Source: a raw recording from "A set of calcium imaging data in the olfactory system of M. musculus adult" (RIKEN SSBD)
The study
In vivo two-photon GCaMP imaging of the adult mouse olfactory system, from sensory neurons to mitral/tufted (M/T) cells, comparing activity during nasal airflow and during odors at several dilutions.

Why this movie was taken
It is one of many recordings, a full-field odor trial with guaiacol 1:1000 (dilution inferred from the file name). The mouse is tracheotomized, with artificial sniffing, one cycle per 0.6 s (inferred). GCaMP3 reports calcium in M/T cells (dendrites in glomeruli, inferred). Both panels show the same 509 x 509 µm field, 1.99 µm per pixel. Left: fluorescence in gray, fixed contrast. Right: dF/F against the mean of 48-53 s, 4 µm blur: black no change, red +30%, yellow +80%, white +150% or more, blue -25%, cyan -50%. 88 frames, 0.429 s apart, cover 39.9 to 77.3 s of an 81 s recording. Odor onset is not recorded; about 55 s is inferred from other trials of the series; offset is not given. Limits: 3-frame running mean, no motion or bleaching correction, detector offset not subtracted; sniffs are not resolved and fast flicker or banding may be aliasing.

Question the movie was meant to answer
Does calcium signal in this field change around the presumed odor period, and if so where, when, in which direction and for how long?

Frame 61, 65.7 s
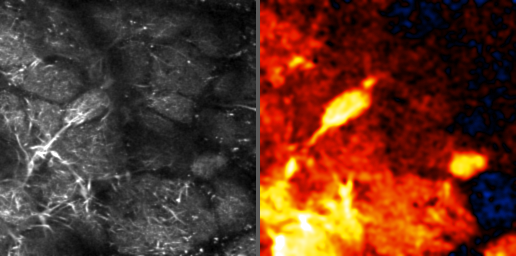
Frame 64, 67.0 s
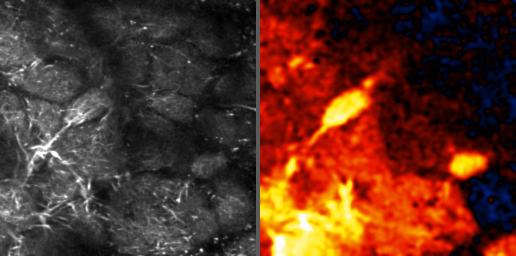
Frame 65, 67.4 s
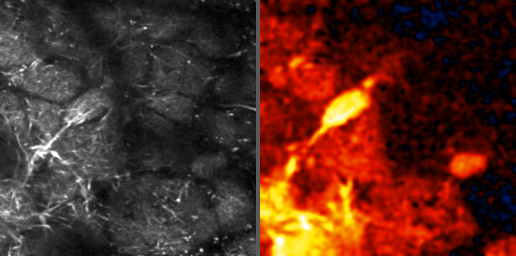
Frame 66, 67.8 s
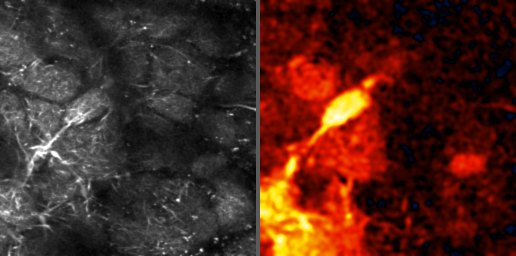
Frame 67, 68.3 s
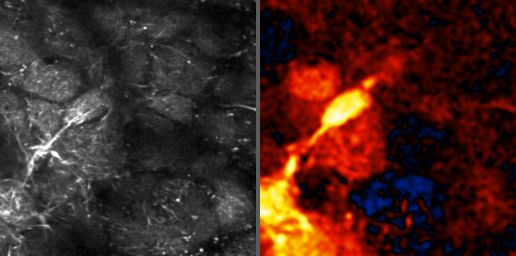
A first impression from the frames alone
A glomerulus almost silent at odor onset ramps up slowly and steps higher when its neighbors switch off. Frames: it stays near reference at 55.4-56.7 s as a dark gap between active neighbors, climbs to about 20% by 67.0 s, steps to about 34% at 67.4-68.3 s with raw brightening filling its outline, then fades to about 6% by 74.3 s. Spillover fails, since it would be greatest at the response peak. Inference: inhibition from strongly driven glomeruli masks a real excitatory input and is lifted at their collapse; alternatives are a slowly building sensory input or an offset response of its own receptor.

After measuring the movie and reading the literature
Late-rising glomerulus jumps when the odor response ends
In a mouse smelling guaiacol, one relay station of the smell circuit barely responds when its neighbors light up, brightens slowly from about five seconds later, and jumps to its maximum as several neighbors go dark, in both trials examined; the jump is shared with other regions, but the slow rise was found in this one alone of 18 regions measured.

The cause of this event cannot be tested with the movies available: there is no sensory-input signal, blank, lower dilution or stimulus record. What can be tested is the event itself.

Most of the lower and left field brightens at about 55.4 s. An oval glomerulus between the bright top-left and elongated ones hardly changes. It then rises slowly and, when many glomeruli switch off at 67.4-68.3 s, goes up instead of down, peaking near 48% at 68.25 s and fading by 75-77 s. This repeats in trial 8, an independent recording of the same field (noise correlation 0.02). The jump is 19.7 and 19.6 points, against a largest pre-odor excursion of 6.1.

The two parts differ in how special they are. The ramp passes in 1 of 18 regions measured, the oval. The step passes in 5 of 18: oval, lower right, right edge, top and, weakly, bottom-left. Among 256 grid tiles, 29 step and 4 both step and ramp, three of them in the oval and one at the right edge.

The small early rise of 8-10% is at least partly haze: strongest at the rim and anticorrelated with the oval's fine texture. The texture signal alone is flat or slightly low until about 60 s, reaches about 30%, then 61-70% at offset. Its own response is thus delayed by about 5 s. An early dip below baseline is not established. Smoothing blurs timing by 0.4 s but cannot produce the ramp. Lateral motion is too small; slight focus drift in trial 8, and a roughly 9% texture gain elsewhere at offset, may affect the step's size.

Disinhibition by neighbors is possible but not favored. Neighbors fall fastest before 60 s, when the oval is nearly flat. The step starts as bottom glomeruli collapse, but the touching top-left one falls mostly a frame later and the elongated one after the step. Regions far from the oval also step. On the other side, a glomerulus suppressed during the odor steps up too, as disinhibition would predict, and some non-collapsing regions do not step, so the event is not uniform. Odor offset could drive both collapse and step. Slow input plus a shared offset event is my preferred reading; airflow change remains open.

The source paper was not found. The nearest paper opened, PMC4219419, already reports slowly increasing and off responses in mitral cells during 15 s odors; PMC8059884 reports slow glutamate input with matching M/T calcium, and PMC6768483 post-odor sensory responses. What is left as new is the combination in one glomerulus of one field, in two trials.

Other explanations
1. Disinhibition by neighbors, the first reader's reading (about 22%). For: near-silence when neighbors peak; step begins in the frame when bottom glomeruli collapse; the lower-right glomerulus, suppressed by 10-16% early, also steps by 20 points and borders collapsing ones. Against: ramp does not follow neighbor decline; top-left falls mostly a frame later and elongated after the step; early suppression of the oval not established; several stepping regions are not beside the oval; bottom-left steps while strongly active; published imaging found little evidence for lateral suppression. Odor offset is a common cause giving the same timing.
2. Airflow or pressure change at valve switching acting on mechanosensitive sensory neurons (about 13%). For: the step is shared by 5 of 18 regions; valve-linked mechanosensory and post-odor responses are published for lateral-bulb sensory neurons. Against: no matching transient in the oval at presumed onset; it does not explain the ramp; untested without a blank.
3. Receptor-level inhibition, antagonism or saturation relieved as concentration falls: one way to get the offset event, included in the 58%; nothing here isolates it.
4. Spillover or haze: accounts for at least part of the early 8-10%; rejected for ramp and step (texture projection; haze was falling at the step).
5. Motion or focus artefact: about 3% for the main effect. Slight z drift in trial 8 and a roughly 9% texture gain elsewhere at offset could contribute to the step's size but not its outline, ramp or reversal. Texture projection gives relative amplitude only.
The remaining few percent is unassigned.

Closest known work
Nearest: PMC4219419, passages opened. Same: two-photon calcium in mouse mitral cells during 15 s odors; late-starting, slowly rising and persistently increasing responses, and occasional off responses. Differs: cell bodies, not a glomerulus; no ramp-plus-step timed against neighbors described in the passages read; no off responses in almost 1000 external tufted cell-odor pairs. Left as new: only the combination in one glomerulus within a field of collapsing neighbors.
PMC8059884, passages opened: same: slow facilitating rises, recruited in weakly responding glomeruli at higher concentration, with matching glutamate and M/T calcium. Differs: 2-8 s odors, no such off-step in the passages read; argues against lateral suppression.
PMC6768483, passages opened: same: glomeruli responding at odor removal. Differs: sensory terminals, lateral bulb, partly mechanosensory, mainly low concentration.
PMC6397952, passages opened: OFF-like M/T responses to concentration decreases. Differs: not imaging of glomeruli; sniff-to-sniff steps.
PMC11908152, passages opened: suppression and non-monotonic M/T glomeruli modeled with interglomerular inhibition. No offset rebound in the passages read.
PMC7335155, passages opened: receptor antagonism in mixtures; no guaiacol or offset result in the passages read.
PMC3578271, not opened (abstract): juxtaglomerular neurons encode odor offset.

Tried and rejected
Step private to the oval: rejected, 5 of 18 regions step. Ramp as a mirror of neighbor decline: not supported. Spillover as cause of ramp and step: rejected. Lateral drift and repeated frames: rejected. Focus change as the main cause: unlikely, but small z drift in trial 8 not excluded. Trials 7 and 8 being one recording: rejected. Inhibitory dip at onset: not accepted; trials differ before onset and ring subtraction depends on the coefficient chosen. Withdrawn: the 12-point bumps in elongated and bottom-left as equal steps. By the a check jump test bottom-left passes at only 4-5 points and elongated fails (9.4, 3.9; null 8.4); by the 61-64 s reference of a check they change by 1.3 and -4.9.

